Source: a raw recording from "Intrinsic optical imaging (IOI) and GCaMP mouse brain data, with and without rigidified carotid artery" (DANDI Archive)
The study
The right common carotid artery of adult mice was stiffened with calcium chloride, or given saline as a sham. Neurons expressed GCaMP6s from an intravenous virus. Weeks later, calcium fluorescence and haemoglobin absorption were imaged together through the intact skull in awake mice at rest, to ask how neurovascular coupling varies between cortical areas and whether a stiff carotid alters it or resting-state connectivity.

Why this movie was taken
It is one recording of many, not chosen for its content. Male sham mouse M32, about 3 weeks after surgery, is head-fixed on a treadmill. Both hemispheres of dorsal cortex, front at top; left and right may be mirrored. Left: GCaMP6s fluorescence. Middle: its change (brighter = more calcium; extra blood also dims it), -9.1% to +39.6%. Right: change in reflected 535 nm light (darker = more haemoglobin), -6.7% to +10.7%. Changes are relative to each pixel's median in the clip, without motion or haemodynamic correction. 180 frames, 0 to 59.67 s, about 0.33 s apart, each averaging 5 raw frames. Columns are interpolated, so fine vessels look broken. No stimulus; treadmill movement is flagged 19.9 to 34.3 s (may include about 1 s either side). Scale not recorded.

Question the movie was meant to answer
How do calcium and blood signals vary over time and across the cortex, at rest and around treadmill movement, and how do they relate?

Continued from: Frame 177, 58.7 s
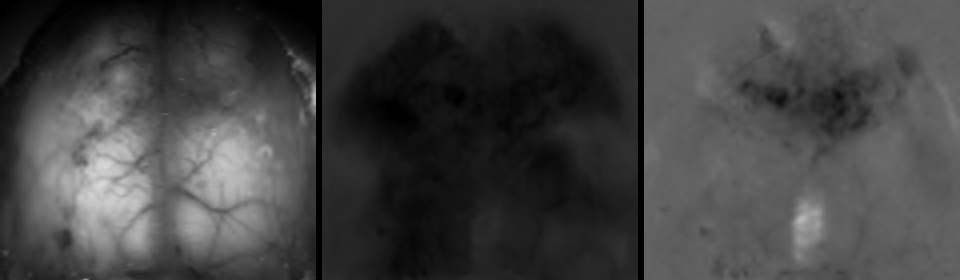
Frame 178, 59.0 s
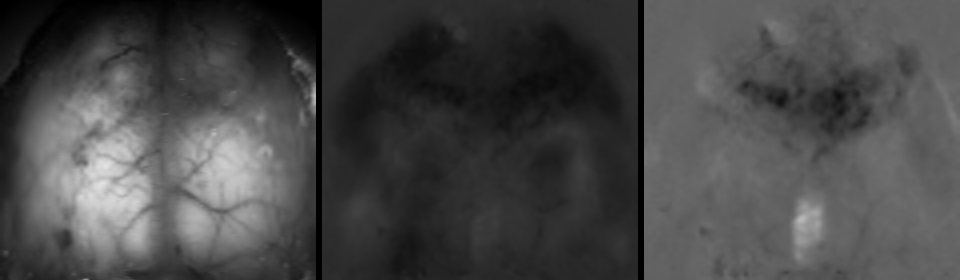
Neurons across mid-to-posterior cortex in both hemispheres regain activity together, partly lifting the widespread low state. GCaMP6s rises within a third of a second from well below its median to near it, extending the posterolateral recovery toward the midline. Frontolateral and medial frontal cortex stay low, so the front-to-back contrast persists. A shared thalamic or callosal input, or a small rise in arousal, is probably re-engaging posterior networks. The modest size makes this more a release from quiet than a burst like that at 45.7 s, and on one side a patch stays low inside a brighter rim, so recruitment is uneven.

Reflectance barely changes, including at the sinus, so neither blood loss nor a new brain shift explains the recovery. A compact medial frontal calcium spot also softens while its dark reflectance counterpart stays. Fixed absorption therefore explains less of that spot's dimming than I suggested at 58.7 s, and neuronal quieting probably contributed. Any coupled blood response would come later.

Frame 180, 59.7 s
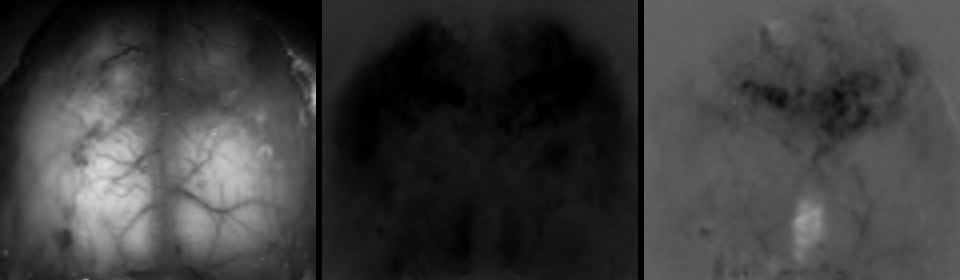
Neurons across both hemispheres fall quiet together as the clip ends, so the 59.0 s recovery was a brief fluctuation rather than the lasting release from quiet I suggested. GCaMP6s drops over two successive frames, deepest in frontolateral cortex on both sides. Posterior cortex follows: the brighter rim around the one-sided low patch fades, and paired low strips appear beside the posterior midline by 59.7 s, probably in retrosplenial or medial visual cortex. Withdrawal of shared thalamic or callosal input, or falling arousal, could do this, with indicator decay smoothing the decline.

Reflectance falls by about 1% across both hemispheres within two frames of the 59.0 s recovery, and fine posterior vessels become clearer. The change fades beyond the cortex, and its lag resembles the dips after earlier resting events, so it is probably a coupled rise in blood volume that also deepens the calcium fall slightly; an illumination change is less likely but not excluded. It does not match the deeper frontolateral calcium pattern, and the medial frontal dark spots and bright sinus stay put, so blood or brain shift explains only part of this quieting.

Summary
Cortical neurons raise calcium when they fire, and nearby arterioles then dilate, so haemoglobin typically rises about a second later. At rest, neurons in both hemispheres were active in brief, largely mirrored events: broad ones at 2.0 and 10.7 s, lateral patches at 6.3, 13.7 and 17.0 s, and a posterior burst at 18.0 s. Small, broad haemoglobin rises followed several of these within about a second. The posterior burst preceded flagged movement, and posterior vessels darkened by 19.0 s. With movement, mirrored mid-to-posterior patches, probably somatosensory and parietal, switched on around 21.0 s and fired for over ten seconds, weakening earlier on one side. Haemoglobin rose beneath them by 22.3 s and was clear on both sides at 30.7 s. Calcium collapsed between 33.3 and 34.7 s; hyperaemia under the stronger patch outlasted it, nearly clearing by 38.7 s. Calcium then stayed low, with brief regional events, a bilateral recovery at 45.7 to 46.0 s and a weaker one at 59.0 s, before a shared decline at 59.7 s, deepest frontolaterally.

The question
The movie answers this partly. Around movement the relationship is visible: calcium surges at 21.0 s, haemoglobin follows by 22.3 s, both patches overlie dark reflectance at 30.7 s, and blood outlasts calcium at 34.7 s. The pre-movement burst (18.0 to 19.0 s) shows a similar lag. At rest, coupling is smaller but detectable: posterior reflectance falls about 1.4% in the second after the 2.0 s event, about 1% after 10.7 s, 0.6 to 0.8% beneath both foci after 45.7 s, and about 1% after 59.0 s. Across the resting periods, calcium and later reflectance are moderately anticorrelated at lags of about 0.3 to 1 s (r about -0.5). The small lateral event at 44.3 s has no clear response. Frontal cortex and the sagittal sinus do not follow local calcium. During the bout the brain is slightly displaced and sinus flicker tracks that displacement, but frontal brightening begins at 16 s, before any displacement, so blood changes probably contribute. Without motion or haemodynamic correction, and with one bout in one sham mouse, regional coupling strength and any carotid effect cannot be judged.

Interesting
1. Posterior neurons fired at 18.0 s, about two seconds before the flag. This could reflect arousal or preparation, or whisking and posture changes the treadmill misses. The burst is clear, but its link to movement is uncertain from one bout. Face video, pupil tracking and alignment across many bouts would test it.

2. Calcium in the formerly active patches stayed below median after hyperaemia had mostly gone, with a compact core still low at 42.3 s that blended into its surround by 45.3 s. Local inhibition, adaptation or lowered arousal could explain it. The median includes the bout, which may exaggerate the low level. I am moderately confident, since residual absorption remains possible. Haemodynamically corrected imaging with electrophysiology would test this.

3. The posterior sagittal sinus region was dark during much of the bout, turned bright as it ended, and faded slowly from about 7% above median near 38 s to 2 to 3% at the end. The brain was by then almost back in place, so lowered venous volume that refills slowly is more likely than a lasting offset. In other mice, locomotion produces an early haemoglobin fall in large draining veins and a more sustained one in meningeal vessels (PMC11931294), although a fall outlasting the bout by tens of seconds is not established there. Two-photon imaging of the sinus and dura, image registration and intracranial pressure recording could separate them.

